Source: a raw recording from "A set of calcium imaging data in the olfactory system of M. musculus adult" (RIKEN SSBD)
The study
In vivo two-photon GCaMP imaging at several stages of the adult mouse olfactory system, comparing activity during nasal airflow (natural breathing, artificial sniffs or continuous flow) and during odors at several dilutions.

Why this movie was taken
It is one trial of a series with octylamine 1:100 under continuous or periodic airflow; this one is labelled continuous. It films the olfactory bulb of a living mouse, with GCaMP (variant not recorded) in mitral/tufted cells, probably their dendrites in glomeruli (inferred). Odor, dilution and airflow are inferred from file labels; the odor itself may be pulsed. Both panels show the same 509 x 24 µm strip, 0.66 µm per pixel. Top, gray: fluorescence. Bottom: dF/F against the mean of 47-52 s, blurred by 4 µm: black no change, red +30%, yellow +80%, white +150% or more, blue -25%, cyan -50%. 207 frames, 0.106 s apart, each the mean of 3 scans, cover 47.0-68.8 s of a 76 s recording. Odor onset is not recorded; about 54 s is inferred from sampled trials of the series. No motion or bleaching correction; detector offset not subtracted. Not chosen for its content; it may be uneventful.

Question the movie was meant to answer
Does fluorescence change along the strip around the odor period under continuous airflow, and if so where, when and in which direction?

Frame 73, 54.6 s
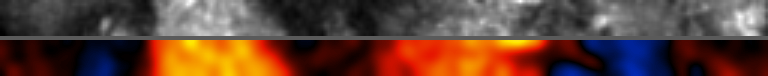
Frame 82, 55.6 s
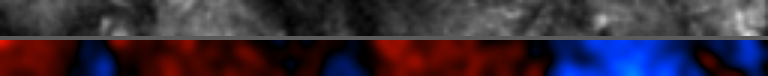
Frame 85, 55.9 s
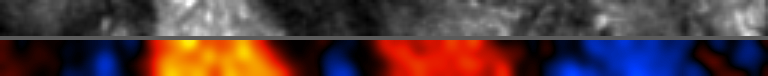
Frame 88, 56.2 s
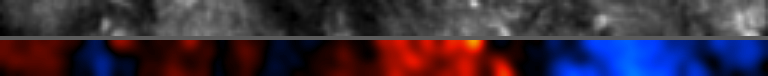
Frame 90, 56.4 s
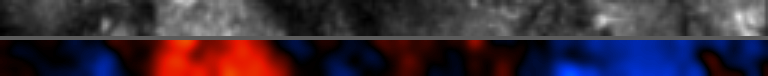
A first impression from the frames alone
The second glomerulus may answer every other pulse with one phase slip, rather than firing at random. The notes call this tuft's odor-period bursts irregular. Listed against the ten pulses of the first glomerulus, its peaks overlap pulses 1 (54.8-54.9 s), 3 (about 56.0 s), 6 (57.7 s), 8 (58.9-59.1 s) and 10 (60.1 s). The only clear outlier is the weak burst at 56.9 s, which falls between pulses 4 and 5. Intervals are about 0.8-1.25 s, mostly near two 0.6 s cycles. Inference: after each strong burst, local inhibition, synaptic depression or a slow burst current leaves the tuft refractory for about one cycle, giving 2:1 locking that slipped once. The slow climb from 58.4 s, before pulse 8, also fits an intrinsic burst oscillator near 1 Hz that the pulses only nudge. Two neighbouring glomeruli would then turn one input clock into different output rates. Six events cannot exclude chance.

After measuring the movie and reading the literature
Neighbour glomerulus bursts unevenly; every-other-pulse rule not shown
In a mouse smelling octylamine, one spot of the olfactory bulb follows ten regular pulses while its neighbour fires uneven bursts, and the idea that the neighbour answers every second pulse failed a chance test in this recording and in all three others examined.

The tests that would decide this were not possible: varied pulse intervals, sensory-axon imaging in the same glomerulus, and many repeats. What follows concerns one glomerulus in four trials.

Seen: the first glomerulus gives ten pulses 0.604 +/- 0.012 s apart. Its neighbour gives one very large onset response, then uneven bursts at 56.06, 56.96, 57.73, 58.85/59.06, 59.61 and 60.18 s. Most reach 0.6-1.3 dF/F over a baseline SD of 0.09 and involve the whole glomerulus. Motion, clipping and repeated frames do not explain them, and averaging three scans per frame is too brief to make or remove a burst. The first reader's times are right.

Not supported: 'every other pulse with one slip'. Pulses 4 and 7 are silent at their peaks, but pulse 2 is hidden by onset decay and pulse 9 has a small response. The two bursts at 56.95 and 58.85 s come 0.42 and 0.53 s after pulses 4 and 7, so they could equally be late answers to those pulses. Alternation is significant in 0 of 4 trials (p = 0.18 here; 0.62, 0.47, 0.68 elsewhere; combined 0.57). A one-slip pattern would be detected only 47% of the time per trial, so a slip in this trial is not excluded. In the other continuous trial two clear bursts lie 0.42-0.45 s apart, against an obligatory one-cycle refractory period.

Coupling to the clock is the harder question. Under continuous flow, lock to the first glomerulus is no better than free-running activity (r = 0.00 and 0.23; p 0.80-0.84 and 0.13-0.22), and bursts continue after the pulses stop. But in 2 of 2 periodic trials lock (0.55, 0.44) exceeds all 96 free-running continuous segments, and the pulse-rate signal dips in the gap between glomeruli, against simple bleed-through. Other nulls are weaker (p 0.004 to 0.19). So this glomerulus is not independent of pulses in general; under continuous flow coupling is weak or unproven.

The best account is an onset response followed by bursts of variable timing and size, with weak coupling. Whether they arise from tufted-cell or network bursting, known in slices, or from irregular sensory input is untested.

The likely source paper could not be read. Nearest opened is PMC8059884: coherence with inhalation varies between glomeruli and falls with concentration. What remains is one modest calcium-imaging example, and a lead that periodic airflow may improve locking.

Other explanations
1) 2:1 locking with refractoriness and one slip, about 0.08. For: silent pulses 4 and 7, gaps near two cycles, low power. Against: 0 of 4 trials significant; Oca_1 has one clear pair of bursts (prominence 0.3 or more) 0.42-0.45 s apart (57.69, 58.14 s), so no obligatory one-cycle refractory period. 2) Coupling to every pulse, variable in size or latency, on top of irregular bursting, about 0.25 (overlaps the best account). For: periodic lock, 2 of 2 trials; pulse-rate amplitude falls in the gap between G1 and G2 and rises again in G2 with a lag of 0.1-0.26 cycle, which argues against simple bleed-through from G1. Against: nulls disagree. The pooled-trial null gives p = 0.06 and 0.19 (it includes segments with airflow pulses), phase-randomised surrogates 0.004 and 0.14, and the phase test depends on threshold and peak interpolation (p 0.0004 or less to 0.22). 3) Irregular sensory input, about 0.15, inseparable here. 4) Motion, clipping or display artefact, under 0.03.

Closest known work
Nearest opened: PMC8059884 (passages): glutamate input to mitral/tufted dendrites at 2 Hz inhalation; coherence with inhalation varies strongly across 189 glomerulus-odorant pairs and falls with concentration (0.86 to 0.56). Same: glomeruli differ in how well they follow one clock. Differs: glutamate sensor; no cycle-skipping in passages read. Left as new: only one example of calcium bursts of variable timing next to a faithful glomerulus. PMC5776129 (opened, passages): in slices, external tufted cells burst rhythmically and mitral cells show spontaneous slow depolarizations; differs: in vitro, no pulsed odor. PMC4254087 (opened, passages): rat mitral cells entrained to respiration within bursts over 100 s long; differs: far slower, no odor. PMC6597857 (opened, passages): inhalation-linked dynamics at 0.25 Hz, too slow to test skipping. PMC5830510 and PMC6666334: tried, not in the open collection, not read.

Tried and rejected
Alternation index, lag-1 correlation, phase uniformity, half-rate amplitude, G1-G2 lock against four nulls, trial correlation, sub-region synchrony, power simulation: none supports 2:1 locking. Against me: Oca_2 lag-1 correlation is negative (-0.48, p about 0.15) and it has the largest alternation index (0.59); half-rate amplitude is matched by 25% of post-odor segments only. Perfect alternation would be found in 98-100% of simulations, a one-slip pattern in 47%. My first draft's '0.38-0.45 s apart' triplet in Oca_1 included a weak shoulder (57.31 s, prominence 0.17); only one pair is clear. Averaging and excerpting: each frame is a mean of 3 scans (0.106 s), under one fifth of the 0.6 s cycle, which cannot create or delete whole bursts but limits latency to about 0.1 s; traces were recovered from 8-bit, gamma-coded, smoothed video without offset subtraction, so dF/F sizes are approximate. The excerpt holds only 10 pulses. Raw data were not available.

